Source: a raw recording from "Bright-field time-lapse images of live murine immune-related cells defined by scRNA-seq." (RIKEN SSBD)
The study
Single live mouse cells were filmed, then isolated by an automated cell picker and profiled by single-cell RNA sequencing, which assigned each cell its type. One set covers three cell lines (T cell, leukemia, hematopoietic progenitor), the other primary blood mononuclear cells.

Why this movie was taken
It is one recording of many in a collection that pairs each cell's label-free images with its sequencing-based type. This cell was assigned to the T cell line; the three lines were imaged as a mixture (inferred from the file name). Greyscale bright field, one focal plane, Nikon Ti2-E, 20x objective; there is no reporter, and brightness is optical contrast that depends on focus. 30 frames, 1 min apart, 0 to 29 min. The field is a 32 x 32 µm crop, enlarged 4x (0.08 µm per pixel as shown; original 0.32 µm), so fine detail is interpolated. The crop appears to be re-centred on the cell in each frame (inferred), so travel across the dish cannot be read. Contrast is fixed; no frames were dropped or averaged. No treatment or stimulus is recorded; medium, temperature and substrate are unknown.

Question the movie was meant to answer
What do the outline, surface and internal texture of a single T-line cell look like over 29 min, and do they change?

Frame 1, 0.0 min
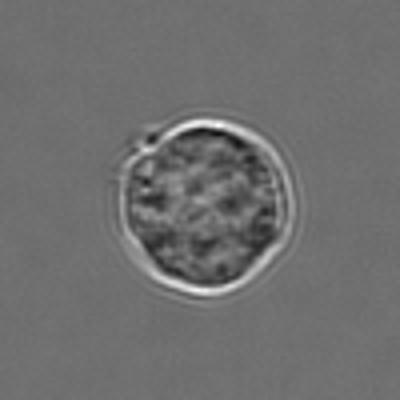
This is a single cell of a mouse T cell line, a proliferating lymphoid cell that normally grows in suspension. A thin actomyosin cortex under its plasma membrane pulls the surface toward a sphere. Where the cortex weakens or detaches, internal pressure can push out a bleb, and where actin polymerises, the membrane can ruffle or extend. In lymphoid cells generally, a large nucleus fills most of the volume, leaving a narrow rim of cytoplasm with mitochondria and vesicles. With no stimulus recorded, the movie probes the cell's baseline behaviour: how far cortex and organelles rearrange over half an hour in a cell whose identity was later assigned by sequencing.

At the start the cell is rounded and unpolarised, about 13 to 14 µm across, with a continuous boundary and no leading edge or uropod, so it appears intact and is not visibly crawling. Its outline is not a perfect sphere: flatter stretches meet at blunt corners, and a shallow notch holds a small dark body, which could be a membrane protrusion, a vesicle or attached debris. Mottled contrast fills the interior, probably from organelles and nuclear texture superimposed, and no nuclear edge can be traced. A second line inside one flank may mark a low bulge of the surface, though defocus could produce it too.

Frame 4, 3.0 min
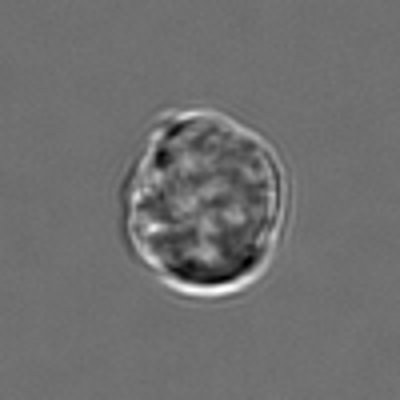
The cell's surface is changing within minutes, taking the cell from nearly round to a blunt, slightly elongated shape. Little changes in the first minute; by 2 min the flank beside the notch has flattened and the outline has become angular, and by 3 min the cell measures roughly 14 by 12 µm. Uneven actomyosin tension probably drives this, with stiffer stretches flattening while cytoplasm pushes out softer ones. A non-spherical cell rolling in suspension could give a similar change of outline. No distinct leading edge or uropod has formed, so this is not clear polarisation.

The double contour along one flank persists, with an almost even spacing of about 1 µm while the outline changes around it. A bulge or fold should vary in width and taper, so a doubling of the edge by the optics is likelier than a membrane structure. The small body at the notch stays near that shoulder, so it is probably attached to the cell, though membrane and debris remain possible. Interior mottling rearranges between minutes, through organelle movement, rotation or both; the stronger dark crescent inside one pole may partly reflect a change in focal height.

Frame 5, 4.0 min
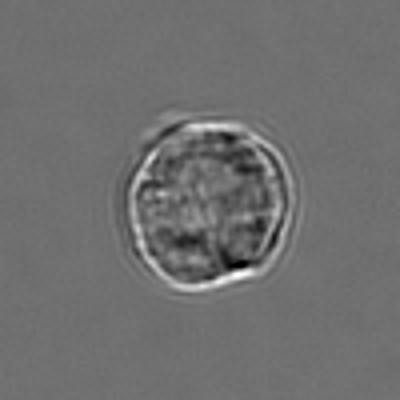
The cell has pulled back toward a rounder shape within a minute, so its elongation was a passing fluctuation and not the start of stable polarity. It now measures about 13 µm across. Cortical contraction, with cytoplasm shifting to other parts of the cell, could do this, but so could rotation of a non-spherical cell.

The pole that was smoothly convex now has a slanted, slightly indented stretch, and the dark crescent inside it has shrunk to a patch beside the dent. The dent is a real change of the surface, because the whole edge moves inward there. The double contour on the adjoining flank is longer and clearer, but its lines are still roughly 1 µm apart. That unchanged spacing still fits optical doubling of the edge better than a bleb or fold, although overlapping membrane cannot be excluded.

The small body at the opposite shoulder is no longer distinct. A faint blur lies just outside the boundary there, possibly a thin membrane flap out of focus, so its identity and attachment are less certain than I suggested.

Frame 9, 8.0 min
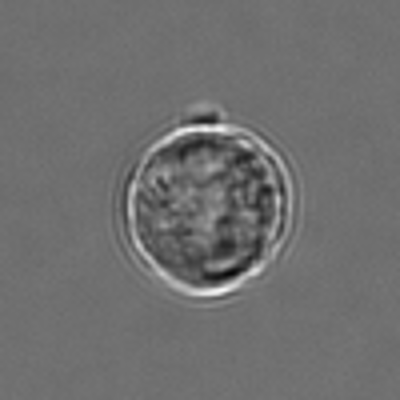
The cell's surface keeps changing locally while the body returns to a nearly round shape. The dent has largely smoothed out by 5 min, flat facets and corners appear at 6 min, and by 8 min the main body is close to circular, about 13 µm across without its projection. Shifting actomyosin tension that never settles into one axis could explain this, and no front or rear has formed.

A small nub stands at one shoulder at 6 min and is not distinct at 7 min; by 8 min a cap about 3.5 µm wide and 2 µm tall sits on the nearby pole, roughly 2 µm farther round. It is probably a bleb or ruffle, since both can form within a minute. At 5 and 7 min, when nothing stands out from that edge, a dark spot lies just inside the shoulder, so the same body may then lie over or under the cell; attached debris remains possible.

The double contour stays on the same flank with the same spacing of about 1 µm. A bleb would not, because blebs typically expand within about 30 s and retract in 1 to 2 min [PMC4632591]. An optical doubling of the edge now fits best, so the contour cannot show whether the cell has rolled.

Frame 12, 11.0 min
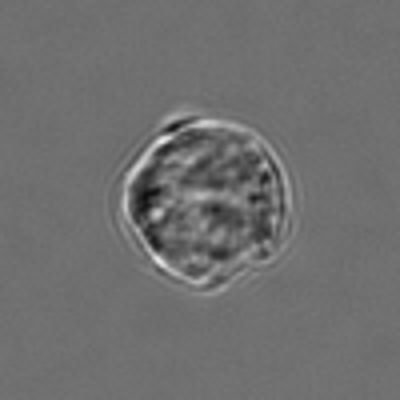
The cell's surface keeps remodelling without settling on a direction. It stretches briefly to about 14 by 12.5 µm at 10 min, then shortens into an angular shape by 11 min, with a blunt corner on one flank and an indented stretch between two lobes on the other side. Uneven cortical contraction could explain this, and no stable front or rear has formed.

The indented stretch lies at the lower end of the double-contoured flank, near where the dent was at 4 min. A cleft appears there at 9 min, the edge is flat at 10 min and it is hollow again at 11 min. This suggests a recurring site of contraction or a persistent fold, if the cell has not turned meanwhile.

The projection shrinks to a compact bead, shifts toward the shoulder, then spreads into a low flap. Lasting at least three minutes while changing form, it fits a ruffle or membrane flap better than rigid debris or a single quick bleb. At 9 min the double contour also appears on the opposite flank, as expected if the optics double edges along one fixed axis, which strengthens that reading.

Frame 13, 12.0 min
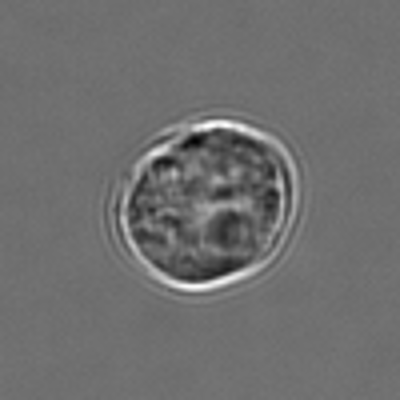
The cell's surface has filled out the indented stretch within a minute, so the two lobes merge into one continuous, slightly flattened edge. The body becomes a smooth oval of about 14 by 12.5 µm. Easing of local contraction, letting internal pressure push the surface back out, would explain this. It favours a recurring contraction site over a permanent fold, though a fold turning out of focus is possible.

At the opposite shoulder the flap has flattened to a faint outer line beside a shallow notch, as a ruffle folding back or moving out of focus would. The double contour on its usual flank is clearer but still about 1 µm wide, so it adds nothing about membrane or rolling.

Inside, the dark patches at one pole have weakened while others lie beneath the flap's shoulder, so contents have shifted or the focal height has changed. A rounded, darker area about 3 µm wide now stands out near the former dent. It could be a nucleolus or a vacuole, but one focal plane cannot tell.

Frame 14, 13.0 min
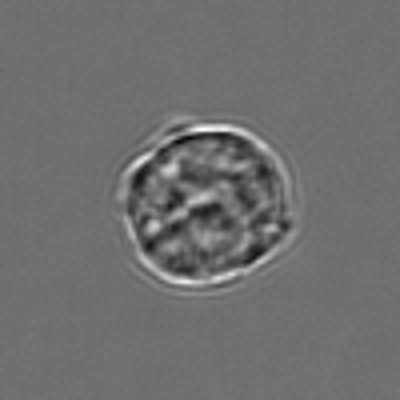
The cell has turned angular again, changing from a smooth oval into a blunter body about 14 by 12.5 µm with a corner at the lower end of the usual double-contoured flank. Uneven cortical tension probably drives this. A straight edge runs from that corner along the site of the earlier dent, so this stretch stays mechanically active, now flat rather than hollow. The double contour itself has faded to irregular faint lines, probably because the edge has changed its angle or focus there.

At the opposite shoulder, the flap stands off the cell again as a thin, low crescent about 4 µm long, with a lobe bulging beside it across a shallow notch. This supports a mobile ruffle or membrane sheet.

The rounded internal area is no longer distinct, which weakens the idea of a stable nucleolus or vacuole. A straight band now crosses the interior, perhaps a nuclear edge or fold. Because the texture changed throughout the cell, a shift in focal height or partial rotation may contribute alongside organelle movement.

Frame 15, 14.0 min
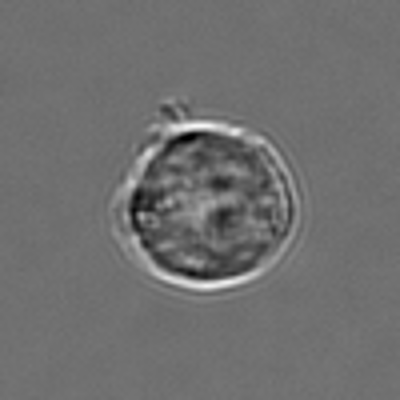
The cell has rounded up again: the corner and the straight edge on the recurrently indented side have given way to one smooth curve, leaving a body about 14 by 13 µm. Local tension there probably eased, letting internal pressure push the surface out, as at 12 min.

At the opposite shoulder, the low crescent has given way to a small forked tuft standing about 2 µm off the surface, while the neighbouring lobe has flattened into a thick, uneven edge. Actin-driven folding of the flap into an upright ruffle or finger-like protrusion would fit. The two tips are only about 1 µm apart, the same spacing as the double contour, so the fork may be one projection doubled by the optics. The double contour has returned on its usual flank at that spacing.

Inside, the straight band is gone, which weakens my nuclear-edge suggestion. Two dark patches now lie near the centre, possibly nucleoli, and a small ring near the flank opposite the double contour could be a vesicle. The generally softer texture suggests that focal height also changed.

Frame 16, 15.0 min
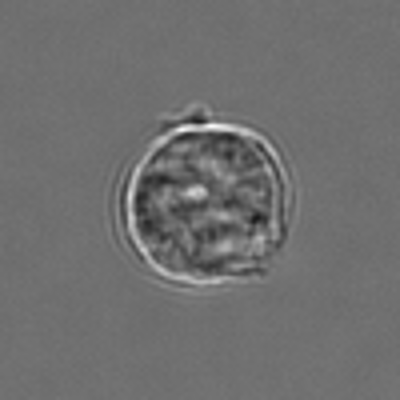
The cell's edge is disrupted again at its recurrently indented site, a minute after that stretch looked smooth. At the lower end of the double-contoured flank, the bright boundary breaks over about 3 µm, and short dark lines flare from both sides of the gap. Local contraction that buckles the membrane into a cleft or small ruffles would fit, as would a fold turning partly out of focus. The rest of the body stays round, about 13 µm across, with no visible spill of contents, so rupture is unlikely.

On the opposite side, the thick, uneven edge has smoothed into a thin, continuous contour, probably as the lobe retracted or left the focal plane. The forked tuft has become a compact bead with a thin sideways tail, consistent with a ruffle folding down.

Inside, a bright spot nearly 2 µm long appears near the centre, possibly a vesicle or lipid droplet drawn out along the axis of the optical doubling. The central dark patches and small ring are no longer distinct, weakening my nucleolus and vesicle suggestions; a focal shift probably contributes.

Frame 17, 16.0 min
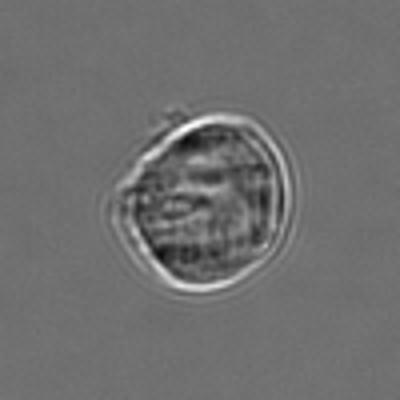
The cell's edge has closed the disrupted stretch and is now deforming elsewhere, which would fit uneven tension moving around the surface without fixing a front or rear. Below the double-contoured flank, the boundary is continuous again, though still flattened, which supports a temporary buckle or fold over rupture. The body has changed from nearly round to angular, about 14 by 12.5 µm.

The side opposite the double contour, smooth a minute ago, now straightens along its upper stretch and ends in a blunt corner. Local contraction pushing cytoplasm into a softer patch would fit, as would partial tilting. Below that corner run two lines about 1 µm apart. Because the usual flank shows the same spacing, longer and clearer than before, both pairs are probably the edge doubled by the optics rather than separate bulges.

The bead has faded to a wispy tuft above the straightened edge, probably a ruffle collapsing or leaving focus. The central bright spot is no longer distinct, which weakens a stable vesicle or droplet. The interior now looks banded from flank to flank, along the same axis as the doubling, so the bands are probably smeared texture rather than structures.

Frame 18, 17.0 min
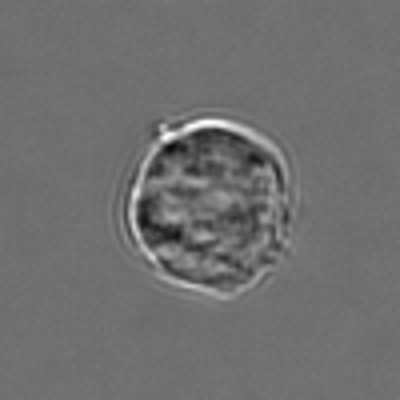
The cell's surface has smoothed on one side while its recurrently indented site is disturbed again. The corner seen a minute ago has merged into a smooth curve, as expected if local contraction eased and pressure pushed the surface out; partial tilting remains possible.

On the usual double-contoured flank, the paired lines have broken into faint, irregular segments over about 5 µm, ending in a notch beside a blunt point at the neighbouring pole. Membrane buckling or small ruffles over a contracting cortex would fit, though part of this edge may have left focus. Contents remain enclosed, and the boundary recovered after a similar break at 15 min, so rupture is unlikely.

The wispy tuft is now a stub about 1 µm tall rooted at a bright point on the boundary, supporting an attached membrane projection. The interior's bands have become patches, weakening any reading of them as stable structures.

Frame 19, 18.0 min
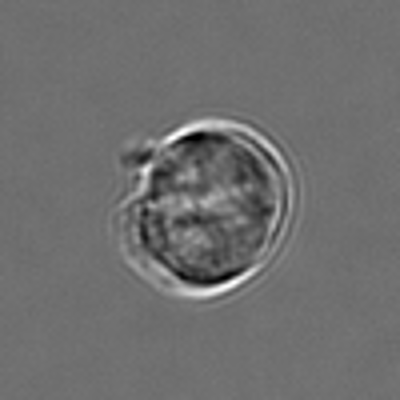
The cell has pushed out a broad, shallow bulge on the flank opposite the usual double contour, where the edge was a smooth single curve a minute ago. A thin outer line now runs about 8 µm along that flank, standing up to 2 µm outside a darker inner boundary, and a sharp notch marks its upper end. The gap is wider than the even 1 µm spacing of the double contour and tapers, so this is a real change of the surface. The pale, texture-poor strip between the lines suggests organelle-poor cytoplasm, as in a bleb whose membrane has lifted off the cortex. A flat ruffle would look similar, and a focal shift may exaggerate it.

On the usual flank, the broken segments have rejoined into a long, continuous double contour, and the notch and blunt point have smoothed away. This recovery again argues against rupture.

The stub at the shoulder has become a dark, blurred projection nearly 3 µm long, now about 2 µm farther from the pole, consistent with a ruffle extending, tilting or sliding. The interior has lost its strong patches beside the new bulge, so its contents have shifted or focus has changed.

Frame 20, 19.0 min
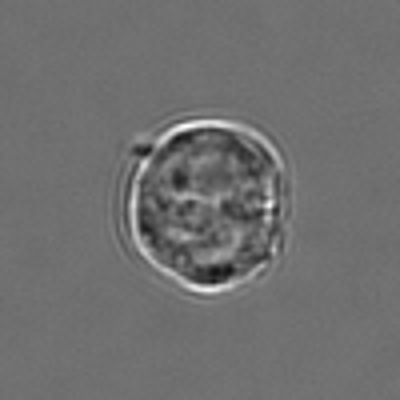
The cell's broad bulge has disappeared within a minute, leaving one smooth boundary between the positions of its former inner and outer lines. Actomyosin reassembling beneath a bleb could pull it back this fast, since blebs typically retract in 1 to 2 min [PMC4632591], and a ruffle folding down would look similar. The opposite flank has changed at the same time: over about 8 µm, its double contour gives way to a straighter edge of short bright and dark segments, the longest disruption so far. Cortical contraction buckling the membrane would fit, with contents still enclosed and the body now about 13.5 by 12 µm.

Since about 15 min, disruption of one flank has often come with smoothness of the other. Cytoplasm pushed between them could link these changes, but small tilts or focal shifts could too. Doubled lines appearing on both flanks are no support for such a link, because the optics can double both edges at once.

The projection has shortened to a compact stub about 2 µm long at the same shoulder, supporting attachment. Inside, distinct dark spots and a small ring have appeared, but remain unidentified.

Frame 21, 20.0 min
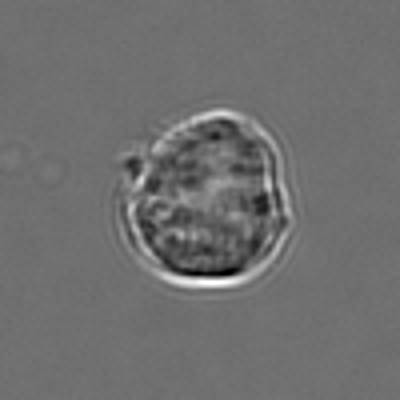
The cell's disturbed edge is now at the shoulder carrying the projection, and the body has turned from a blunt oval into a pear shape about 14 by 13 µm. Above that shoulder the edge has flattened into a slanted stretch rising to a narrow pole, while the opposite pole has become broad. Stronger contraction on the narrow side, pushing cytoplasm toward the broad side, would fit, though tilting could contribute. The broad pole is not clearly a leading edge.

Around the projection, the boundary breaks into short segments with narrow gaps. Membrane buckling at its base, or a steep fold leaving focus, is likelier than rupture because no contents spill out. The projection stays attached but sits about 2 µm lower along the shoulder, as a ruffle sliding or bending would; partial rotation of the cell could also carry it there.

The usual flank has recovered its double contour, ending at a new blunt point. Disturbance of the other flank with no smoothing lag shows that the alternation I suggested at 19 min is loose at best. The interior spots have rearranged too, with one dark patch now beneath the doubled flank.

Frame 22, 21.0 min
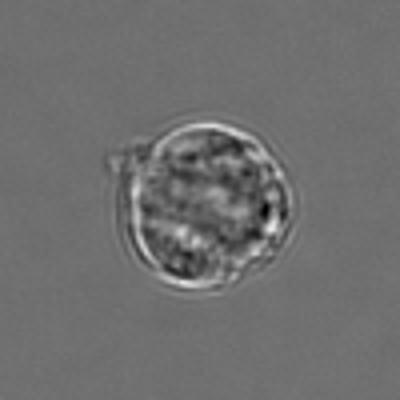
The cell has drawn its narrow pole back in, ending the pear shape within a minute and leaving a nearly round body about 13 by 12.5 µm. The broad pole was therefore not a front, and the cell still shows no lasting polarity.

The disturbance has returned to the usual flank. Its double contour has broken into bright and dark fragments, and the recurrently indented stretch below is now jagged and slightly hollow over about 6 µm. Contraction crumpling the membrane into small folds or ruffles would fit, although tilt or focus may contribute. A faint outer line still encloses much of this region and no contents spill out, so rupture remains unlikely.

At the opposite shoulder, the compact projection has become a flatter flap reaching about 3 µm from the body, as a ruffle unfolding would. Its forked tip may be a single tip doubled by the optics. The boundary below it is smooth again. The dark crescent at the broad pole has shrunk to a patch, so focal height or tilt probably changed too.

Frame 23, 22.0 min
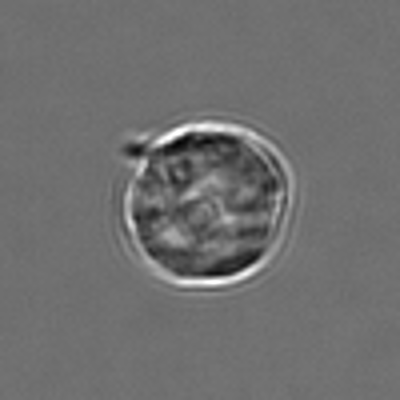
The cell's crumpled flank has smoothed within a minute, leaving a nearly circular body about 13 µm across and still no front or rear. The jagged, slightly hollow stretch is now a continuous convex edge, and the double contour above it has returned over roughly 8 µm. Local contraction easing, so that pressure pushes the surface out and small folds flatten, would explain this. Another recovery at this site makes rupture very unlikely. However, the rim has brightened around most of the cell and dark crescents line both poles, so changed focal height probably makes the recovery look more complete.

The flap has become a compact dark stub about 2 µm long, as a ruffle folding up or turning edge-on would. The edge just above it has flattened into a slant. The flank below it stays smooth while the usual flank is smooth too, so disruption of one flank need not alternate with the other.

Inside, a pale bent band and small ring have appeared near the centre, but may be superimposed organelles.

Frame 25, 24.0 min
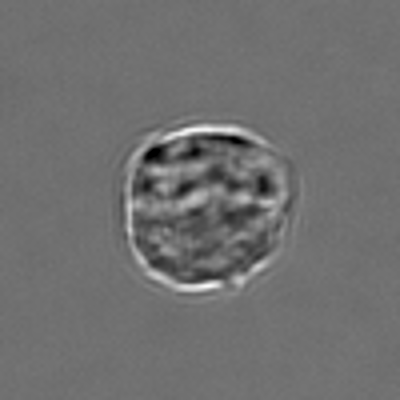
The cell has pushed out and then drawn back one flank within two minutes, so its surface is still shifting without setting a front. At 23 min the double-contoured flank forms a blunt point between a straightened edge above and a slightly hollow one below, as if contraction on both sides squeezed cytoplasm into it. By 24 min the point is gone and the body is about 13 µm across, with its double contour faint and broken over roughly 6 µm. Below, a straight edge ends at a notch holding a bead about 1 µm wide, so the recurrently indented side is buckling again, with no contents spilling out.

The projection, compact and slightly lower at 23 min, is no longer distinct by 24 min. A dark spot lies just inside its shoulder, as at 5 and 7 min, so the projection may have folded over or under the body rather than been lost. The opposite flank is now single and straight. The central ring and bent band have given way to broad bands running flank to flank, along the axis of the optical doubling, so they are probably smeared texture rather than stable structures.

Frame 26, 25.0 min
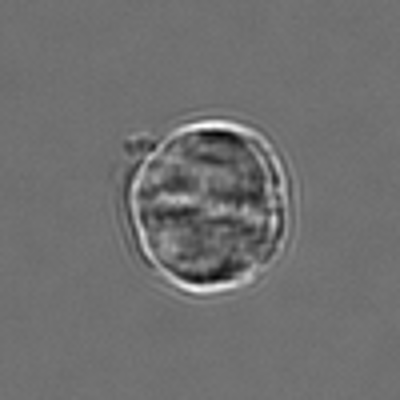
The cell has smoothed its straight, notched edges within a minute, leaving an upright oval about 12.5 by 13.5 µm with no front or rear. Easing of local contraction would explain this, though a focal shift could also smooth the outline. The bead below the usual flank has merged into a thickened, nearly convex edge, as a small buckle flattening would.

The projection is back at its shoulder as a beaded flap about 2.5 µm long, so it had probably folded over the body or left focus rather than been lost, which supports lasting attachment.

On the usual flank, the broken lines have become a double contour about 10 µm long, the most complete yet, but again evenly 1 µm wide. A faint dark strip lies just outside the opposite flank over about 8 µm. Both fit the edge doubled or fringed by the optics along one axis. The interior bands run along that same axis and are at their strongest, which supports this reading. Stronger dark crescents at both poles suggest that focal height changed as well.

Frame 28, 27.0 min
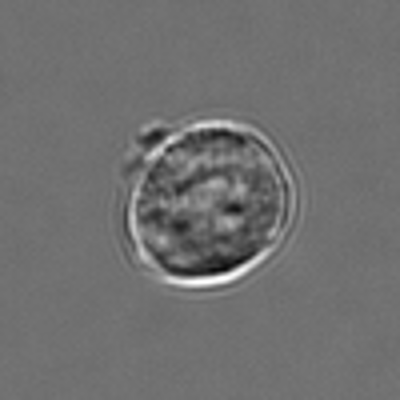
The cell's surface keeps shifting between nearby patches without establishing a front. By 26 min the thickened lower part of the usual flank has smoothed into a single curve, while its double contour has shortened and ends in a break at mid-flank. By 27 min paired lines about 1 µm apart run continuously for roughly 8 µm, and the flank rises to a blunt point above a straight edge, much as at 23 min. Renewed contraction at the recurrently indented site, pushing cytoplasm toward the point, would fit, as would slight tilting.

The projection shortens to a stub, then becomes a dark lobe plus a fainter one, spanning about 5 µm along the flattened shoulder. A ruffle unfolding and spreading would explain this, though part may only have entered focus.

The dark strip outside the opposite flank changes in length and shape. A fringe would do the same as the edge changes its angle or focus, so this is not evidence of a thin membrane bulge. Inside, the bands give way to scattered spots and a curved dark line, so the bands were not fixed structures.

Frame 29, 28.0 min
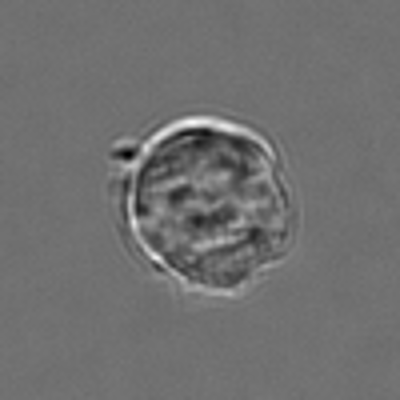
The cell's edge has buckled sharply at its recurrently indented site, turning the straight edge there into a hollow between two lobes, as at 11 min. One lobe is the usual flank, now set off by a second notch at its upper end, about 7 µm away. The other is the adjoining pole, where a low cap about 5 µm wide stretches the body to roughly 14 by 13 µm. Contraction at the notches, squeezing cytoplasm into softer patches between them, could explain this. The flank's double contour has broken up, but a faint line still encloses the contents, arguing against rupture.

The capped pole has lost its bright rim and dark crescent while the opposite pole's rim has strengthened, so tilt probably contributes; a uniform focus change fits less well.

The spread flap has narrowed to a dark, compact projection about 2.5 µm long, slightly farther down the shoulder, with a faint remnant below, consistent with a ruffle folding up. A straight band again crosses the interior, resembling that at 13 min, but remains unidentified.

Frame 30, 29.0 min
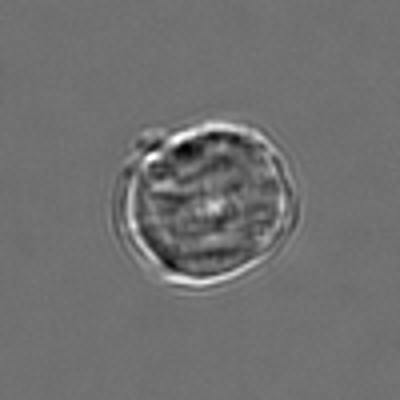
The cell has released its sharp buckle within a minute: the hollow and both notches are gone, the low cap has drawn back into the pole, and the body measures about 13.5 by 13 µm. Easing contraction would let pressure push the surface out. The recurrently indented stretch is now a continuous, nearly straight edge below a blunt point, and the flank's double contour has partly returned. The capped pole has regained its bright rim, so reversed tilt or changed focus probably exaggerates the recovery.

The projection has become a low, blurred flap about 2.5 µm wide, about 2.5 µm farther up the shoulder, beside a narrow break in the rim. A ruffle folding down fits, though partial rotation could move it too. The interior band has given way to a central bright spot and a dark patch beneath that shoulder, so it was not a stable structure.

Over 29 min, the cell remained intact and undivided, with a restless surface but no lasting front or rear. Its projection wandered over about 65° of the edge, while the double contour kept one side and one spacing of about 1 µm, as an optical effect would.

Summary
This T-line cell probably balances a contractile actomyosin cortex against internal pressure. Where tension rises, the surface would flatten or buckle; where it eases, pressure would round it out again. The cell began rounded (0 min), elongated to about 14 by 12 µm by 3 min, and recovered by 4 min. It then alternated between angular, oval, pear-shaped (20 min) and nearly circular (22 min) outlines, usually within a minute or two, and ended at about 13.5 by 13 µm.

One stretch of edge, below the double-contoured flank, repeatedly indented or broke up (4, 9, 11, 15, 17, 21, 24, 28 min) and smoothed again (12, 14, 22, 25 min). A broad bulge, probably a bleb, stood on the opposite flank at 18 min and was gone at 19 min. A projection persisted in changing forms (bead, flap, stub) but wandered over about 65° of the edge, from near one pole (8 min) to well down the shoulder (23 min). The cell did not divide, rupture or acquire a lasting front. Slight tilt or focal shifts probably exaggerated several changes, and the molecular mechanism was not imaged.

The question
The movie answers this partly. The outline is rounded and unpolarised, about 12 to 14 µm across, and changes within minutes (0, 3, 12, 20, 22 min); other T-line cells in the collection also change outline between minutes. The surface carries a recurrent projection (0, 17, 22, 29 min) and a repeatedly disturbed stretch (11, 17, 28 min). One focal plane cannot always separate deformation from tilt. The double contour on one flank is probably not a surface structure: it keeps the same side and a spacing of about 1 µm throughout, and the interior is smeared along the same axis in every frame, which other recordings do not show to this degree. Optical doubling or small movement during exposure would explain both. The internal texture is mottled and changes between spots, bands and patches, but flank-to-flank bands are probably smeared texture. No organelle or nuclear edge could be followed, so that part is unresolved. One cell cannot show which features are typical of the line.

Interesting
1. One stretch of edge repeatedly buckles and recovers. It could be a locally weak or highly contractile cortical patch. The site keeps its direction while the projection wanders, so the two are not simply fixed to one rigid, turning cell, and the same membrane may not return each time. I am moderately confident that this side is disturbed repeatedly, less so about the cause. Labelled F-actin and myosin II, imaged in 3D with and without a myosin inhibitor such as para-nitroblebbistatin, would test this.

2. A changeable projection persists while moving along the edge. When it is missing (5, 7, 24 min), a dark spot lies just inside its shoulder, so it may fold over or under the cell. It may be a lasting ruffle, sliding or carried by partial rotation. I am fairly confident that it stays attached, but unsure that it is membrane. A membrane dye with F-actin and ERM-protein labels, plus Arp2/3 inhibition, could separate a ruffle from debris.

3. The bulge at 18 min was about 8 µm long, up to 2 µm tall and visible in only one frame. Its pale interior, uneven width and short life fit a bleb, since blebs typically expand in 10 to 30 s and retract in 1 to 2 min [PMC4632591]. My confidence is moderate, because a flat ruffle would look similar. Imaging every few seconds with membrane and F-actin labels would show whether the membrane lifts off before actin refills it.

